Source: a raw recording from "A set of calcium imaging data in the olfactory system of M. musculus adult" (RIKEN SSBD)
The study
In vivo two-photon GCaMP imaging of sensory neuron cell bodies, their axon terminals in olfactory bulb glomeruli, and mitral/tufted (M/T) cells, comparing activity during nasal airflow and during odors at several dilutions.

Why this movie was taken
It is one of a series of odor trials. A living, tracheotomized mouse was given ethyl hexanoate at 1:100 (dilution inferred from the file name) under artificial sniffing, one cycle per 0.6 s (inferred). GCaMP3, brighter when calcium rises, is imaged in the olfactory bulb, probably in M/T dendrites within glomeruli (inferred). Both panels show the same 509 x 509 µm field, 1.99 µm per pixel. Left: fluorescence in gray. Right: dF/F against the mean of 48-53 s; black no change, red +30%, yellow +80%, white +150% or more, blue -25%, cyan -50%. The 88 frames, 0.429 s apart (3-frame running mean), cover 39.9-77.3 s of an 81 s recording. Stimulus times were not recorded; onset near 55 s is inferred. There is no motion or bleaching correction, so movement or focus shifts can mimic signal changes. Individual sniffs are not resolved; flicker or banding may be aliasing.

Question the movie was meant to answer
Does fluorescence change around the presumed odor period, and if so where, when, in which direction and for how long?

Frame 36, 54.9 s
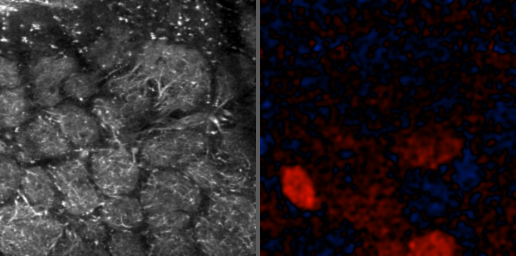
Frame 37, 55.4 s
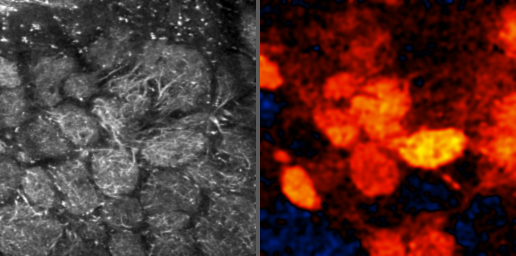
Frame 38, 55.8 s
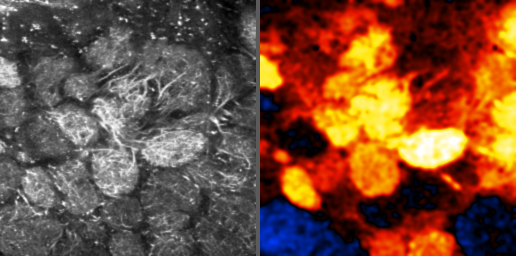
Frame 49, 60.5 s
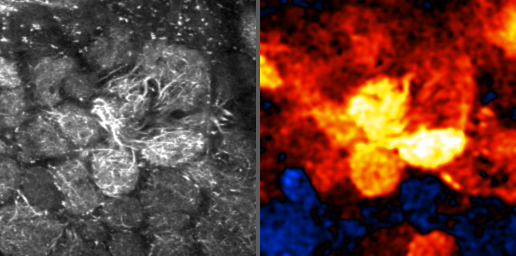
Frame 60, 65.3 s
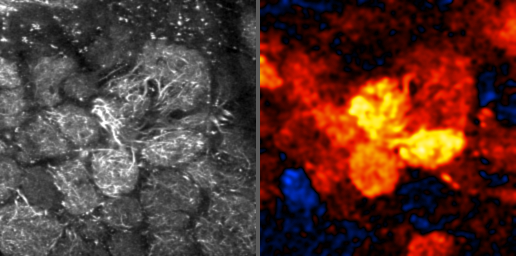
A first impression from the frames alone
Glomerulus-wide suppression during odor followed by a brief overshoot. Seen: the signal falls about 13% at 55.8 s, recovers to about 3% below by 65.3 s while the odor response elsewhere continues, then rises to about 20% above reference at 68-70 s. The edge follows the glomerular border and the notes report recurrence in two repeats. Inference: the ester may cut airflow-driven sensory input (antagonism or an inverse effect at the receptor), with rebound on removal, or interglomerular inhibition may be released. The partial recovery before offset suggests that the suppressing process adapts.

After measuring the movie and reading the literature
Glomerulus dims during odor, overshoots at odor end
In three of three repeats from one field of view, a patch of smell-processing nerve endings in a mouse brain dims when the fruity odor ethyl hexanoate presumably arrives, recovers while other responses continue, then briefly becomes brighter than before when some of its neighbors shut off; the cause is untested.

The tests that would settle the mechanism, terminal imaging, an air-only trial and GABA blockade, cannot be run on these files. What follows separates what is seen from what is guessed.

Seen, in 3 of 3 trials of one field: while ethyl hexanoate excites much of the bulb surface, the lower-left glomerulus loses 16-23% of its fluorescence, climbs back at 1.2-1.4% per second, and jumps to 17-21% above reference after about 67.4 s, fading by about 75 s. It was already declining slowly before odor. Removing that trend leaves dips of 14-21% and overshoots of 23-28%, but makes recovery before offset nearly complete in two trials. The extent of recovery is therefore uncertain.

Could processing produce this? The three-frame mean blurs timing by about half a second but cannot create changes lasting seconds. Drift is at most 0.35 pixel. Blur from bright neighbours would raise, not lower, the signal in the dip. Baseline choice shifts sizes, not signs.

The overshoot is not private. Of 23 hand-placed discs, two dip in every trial, both in the lower-left patch, while six step up at offset, including two strongly excited ones. The lower-right glomerulus dips 1-9% and overshoots 27-33%. Among six unexcited discs deeper dips tend to accompany larger steps (r -0.75), too few to rely on. A separate offset or valve event is thus a serious rival.

Before odor the glomerulus shows a 0.66 Hz line where 0.6 s sniffs should alias, which I read as airflow-locked activity. During odor it falls in 3 of 3 trials while keeping phase, but each fall is only 1.3-1.7 standard errors, and relative to the lowered mean it is 7-22%. Drive is not abolished; whether input is partly cut or output is scaled by inhibition cannot be told.

I lean to odor-recruited inhibition (about 45%). Recovery mirrors the fading population, and the rise coincides with sharply ending neighbours; but the population itself hardly changes at offset. The nearest opened paper, PMC8578712, attributes ester-evoked suppression to feedforward inhibition. PMC8059884 instead found suppressed calcium nearly always with suppressed glutamate, keeping reduced input at about 30%.

The record holds no paper and the likely source, Iwata et al. 2017, could not be found, so it may already plot this. Suppression and airflow-driven baselines are known; what remains is the recovery-and-overshoot sequence, in one patch of presumably one mouse.

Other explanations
1. Reduced sensory input (receptor antagonism or inverse effect, rebound on removal), about 30%. FOR: sniff line lower in LL in 3 of 3; awake M/T calcium suppression is nearly always accompanied by glutamate suppression (PMC8059884). AGAINST: line persists in phase; reduction is weak per trial and seen in 1 of 3 LR trials too. No terminal data.
2. Overshoot is a separate offset, valve or airflow event while the dip is odor-driven, about 20%. FOR: 6 of 23 discs step up, only 2 with a dip; LLb overshoots more than LL with a smaller dip; LL and LR are also elevated at 39.9 s in 3 of 3 trials. AGAINST: among 6 unexcited discs, deeper dips tend to go with larger steps (r -0.75, n = 6, not significant by itself); non-responder onset and offset maps are anti-correlated (-0.55, -0.67, -0.65), though LL makes up much of that area; 17 of 23 discs do not step up consistently. The early map resembles the offset map inconsistently (0.54, 0.02, 0.33).
3. Movement, focus, bleaching, display or averaging, about 3%. Drift at most 0.35 px, sign reverses, border-limited, 3 of 3 trials.
4. Sniff aliasing, about 2%: line of 2-3% against shifts of about 20% lasting seconds.

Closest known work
Nearest opened: PMC8578712 (opened, passages). Same: odor-suppressed M/T tuft calcium with an ester (ethyl butyrate), insensitive to GABA-B block, abolished by APV+NBQX. Differs: GCaMP6f; no offset overshoot in the passages read. What is left as new: the sequence dip, recovery during odor, overshoot at offset, in one glomerular patch.
PMC8059884 (opened, passages): suppressed M/T calcium nearly always paired with suppressed glutamate; supports the input rival. 'Rebound' matched only a reference.
PMC11908152 (opened, passages): suppression of some M/T glomeruli scales with excitation; awake, concentration series; no offset result in passages returned.
PMC13116878 (opened, passages): glomerulus-specific, partly airflow-driven basal activity, so graded decreases are possible; basal maps only.
PMC7335155 (opened, passages): antagonism between odors in sensory neurons; mixtures, not airflow plus odor.
PMC3610170 (opened, passages): apparent offset responses from sniff bursts in awake mice; here sniffing is artificial (inferred).
PMC4633092: tried, not in the open collection.

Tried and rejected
- Motion, focus: drift at most 0.35 px.
- Noise: pre-odor 3 s means in LL span only -1.3 to +5.9%.
- Pre-odor drift: real, but dip and overshoot survive its removal.
- Early event at 39.9 s as template for the overshoot: inconsistent maps; not excluded.
- Complete loss of airflow drive: rejected, the sniff line persists. Checks of the fit: (175,145) has only about 0.5% before odor, and 'centre' rises from 3.0-3.4 to 5.7-6.1% during odor.
- Global normalization as sole cause of the overshoot: rejected.
- Overshoot as private to the suppressed glomerulus: rejected, 6 of 23 discs. My first draft called the overshoot unrelated to dip depth; the n = 6 trend does not support that strong a statement.
- Could not run: air only, other odors, terminals, drugs. A last literature search was refused.

